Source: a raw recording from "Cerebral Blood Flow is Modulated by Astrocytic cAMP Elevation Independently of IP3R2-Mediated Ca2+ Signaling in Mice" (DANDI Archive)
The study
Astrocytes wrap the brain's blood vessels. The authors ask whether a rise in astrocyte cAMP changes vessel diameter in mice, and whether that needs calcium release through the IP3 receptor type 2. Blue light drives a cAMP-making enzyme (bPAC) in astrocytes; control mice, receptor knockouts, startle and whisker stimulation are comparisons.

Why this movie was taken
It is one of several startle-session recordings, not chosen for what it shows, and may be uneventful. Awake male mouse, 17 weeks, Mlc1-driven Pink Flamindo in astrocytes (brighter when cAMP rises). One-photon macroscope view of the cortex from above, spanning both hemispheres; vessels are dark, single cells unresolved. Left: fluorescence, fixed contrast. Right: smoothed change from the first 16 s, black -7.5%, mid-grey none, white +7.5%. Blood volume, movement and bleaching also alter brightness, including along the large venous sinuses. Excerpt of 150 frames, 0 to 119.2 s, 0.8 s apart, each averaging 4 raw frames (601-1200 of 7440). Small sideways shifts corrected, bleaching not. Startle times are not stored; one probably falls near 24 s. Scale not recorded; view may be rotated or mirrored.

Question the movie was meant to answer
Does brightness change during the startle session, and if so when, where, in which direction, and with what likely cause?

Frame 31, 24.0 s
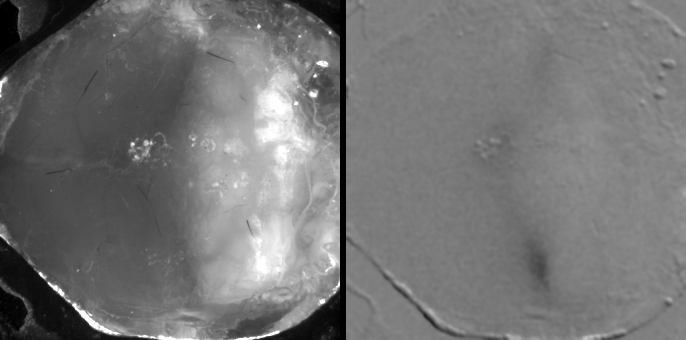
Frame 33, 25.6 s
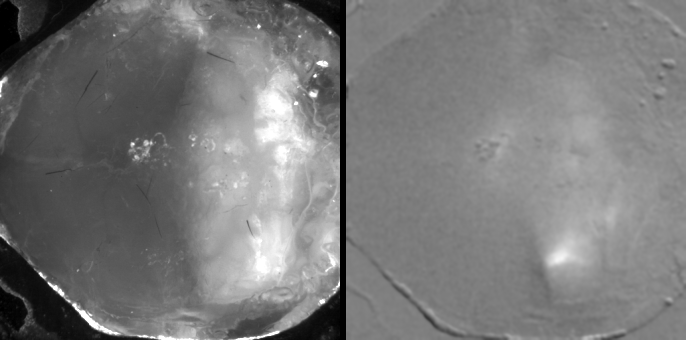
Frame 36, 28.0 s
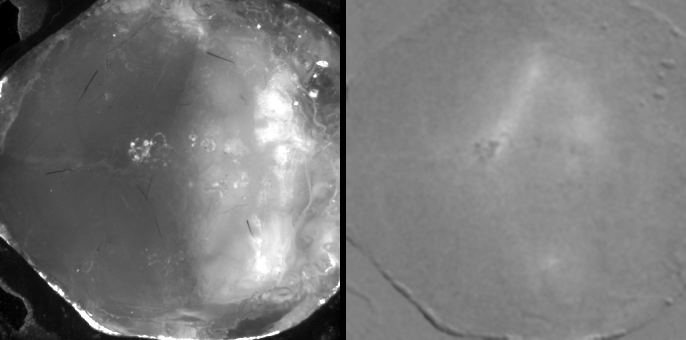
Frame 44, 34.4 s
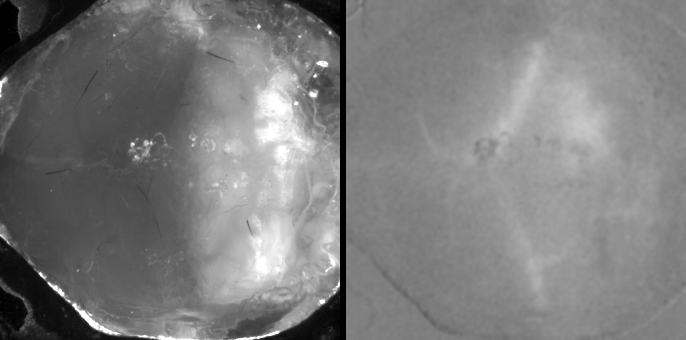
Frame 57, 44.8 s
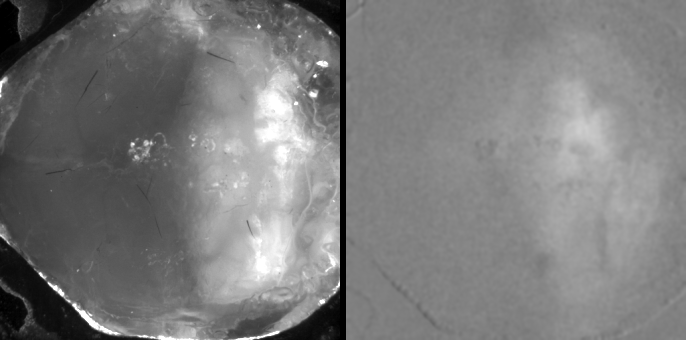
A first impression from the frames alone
A delayed venous-shaped brightening that outlasts the startle movement and returns after the second movement. Seen: the paired bands are clear by 30.4 s, remain after the rim edges weaken near 31 s and fade by about 43 s. A similar phase holds at about 60.8-64 s and is gone by about 73 s. The delay, the vessel-like shape and the repeat argue against simple displacement. Known: dural and draining veins can lose blood around locomotion. Inference: the sinuses either hold less blood or carry better-oxygenated blood after a rise in flow. The delay of several seconds suits an oxygenation change as well as emptying, and an intensity signal alone cannot separate them.

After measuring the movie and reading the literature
Brain's large veins brighten seconds after a startle
In five of five startle recordings, the large veins over the back of the mouse brain looked slightly brighter for roughly 10 to 20 seconds after the first jolt, peaking several seconds later; this is most likely a change in the blood inside them rather than leftover movement or astrocyte cAMP, but the exact cause was not tested.

What could not be tested comes first. One wavelength cannot tell less blood from better-oxygenated blood; there is no body-motion record and no startle-free movie of this view; the source paper could not be opened.

What is seen is firm. After the first jolt a vessel-shaped brightening grows and fades over both arms of the V and a curved tributary. These are the transverse sinuses and a bridging vein, judged by shape. The upper arm peaks at +1.86% at 32 s, the lower at +1.09%, the tributary at +0.63%; the midline sinus is barely involved here. The lower arm dims during the jolt, so this is not a tail of the jolt. After the second movement the upper arm dips to 1.03%, climbs to 1.63% at 62.4 s and is gone by about 73 s.

Movement does not explain it. Offset is at most 0.04 px in the hump; removing shift and defocus patterns leaves at least 96% in this movie; blur strong enough to imitate it would abolish sharpness, which fell only 4%. A small rim residual does decay alongside and is reported for fairness. Astrocyte cAMP fits poorly: the bands are as narrow as vessels and vanish while the broad midbrain/cerebellar patch stays bright.

The late tree follows the first jolt in 5 of 5 startle movies. It is less regular later: it followed 2 of 3 detectable later movements, failed in 208, and appeared twice in 209 without movement above threshold. So 'after the first jolt' is supported; 'after every movement' is not.

The mechanism stays open. I lean to better-oxygenated venous blood because of the delay and the absorbed colour, but the tissue dimming expected from a blood-volume rise came first in only 2 of 5 movies. Emptying remains a serious rival. The first reader left both open, rightly. The transverse sinuses led the upstream sagittal sinus in 5 of 5 first jolts but in only 2 of 4 later humps, with lags near the frame interval in some, so I treat that order as a lead.

The nearest opened paper, PMC11931294, reports an early haemoglobin fall in large draining and meningeal veins at locomotion onset. What remains new is modest: a later phase, peaking about 8-17 s after the jolt, over the transverse sinuses in fluorescence. GFP alone is known to show haemodynamic signals. The practical point is a caution: 1-2% vessel-shaped changes lasting seconds in uncorrected cAMP imaging need not be cAMP.

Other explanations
1. Sinus emptying or narrowing as main cause (about 30%). For: dural and meningeal veins lose blood with locomotion (PMC11931294, PMC4181491); same sign; meningeal veins there did not recover above baseline. Against: the published fall is at onset, this peaks about 8-17 s after the first jolt; no paired edge peaks, though resolution is too low to exclude narrowing.
2. Residual displacement or defocus (about 3%). For: rim residual and a 4% sharpness loss parallel the hump. Against: at most 0.04 px in the hump; regression; synthetic controls. In 215 the upper-arm maximum (31.2 s) does coincide with a second movement, so only its later shoulder counts.
3. Astrocyte cAMP beneath or beside the veins (about 3%). For: the indicator reports cAMP and a slow midbrain/cerebellar brightening accompanies it. Against: narrow vascular shape; it returns by about 45 s while the broad patch stays near +3%.
4. Bleaching, display or averaging (under 1%). Against: reversible, recurs, same in the unsmoothed panel.

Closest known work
Nearest: PMC11931294 (opened, long passages). Spectroscopy in awake mice: at locomotion onset total haemoglobin falls fast in large sagittal draining veins and in meningeal veins; draining veins then exceed baseline, meningeal veins do not within 5 s. Same: large midline/dural veins, movement-linked, same optical sign. Left as new: a late phase peaking about 8-17 s after the first jolt, across transverse sinuses, seen in red fluorescence; the passages read describe no transverse sinuses.
PMC4181491 (opened, whole abstract): most dural vessels constrict in locomotion (-11.2%). Differs: small vessels, diameter, during running.
PMC6893036 (opened, passages): locomotion raises HbO-HbR over cortex. Differs: no sinus tree in the passages read.
PMC12119086 (opened, passages): GFP alone gives haemodynamic signals at locomotion onset; sagittal sinus suspected. Differs: no delayed sinus map.
PMC6981284 (opened, passages): air-puff startle rarely raised cortical astrocyte cAMP.
PMC9010417 (opened, passages): locomotion haemodynamics, no sinuses in the passages read.
PMC5544736 (not opened, abstract opening seen): indicator peaks 567/590 nm.

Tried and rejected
Displacement and defocus as cause: rejected. Smoothing or flank choice as cause: rejected by left panel and three flank distances. Edge-versus-centre profile to separate narrowing from oxygenation: not decisive. Tissue dimming as a general forerunner: only 2 of 5. A hump after every later movement: not so, 2 of 3 detectable ones. Fixed transverse-before-sagittal order: 5 of 5 first jolts but 2 of 4 later humps. Movie 139 as negative control: unusable. Lines were drawn on the late maps, which favours peak size; resting dark bands independently support the transverse arms.
Processing: each frame averages 4 raw frames and the excerpt covers 600 of 7,440. Averaging cannot create a reversible 15 s vessel-shaped signal, but it limits timing and hides fast onset. The first-16-s baseline sets absolute levels; flank subtraction removes common drift only. Small shifts were already corrected upstream.

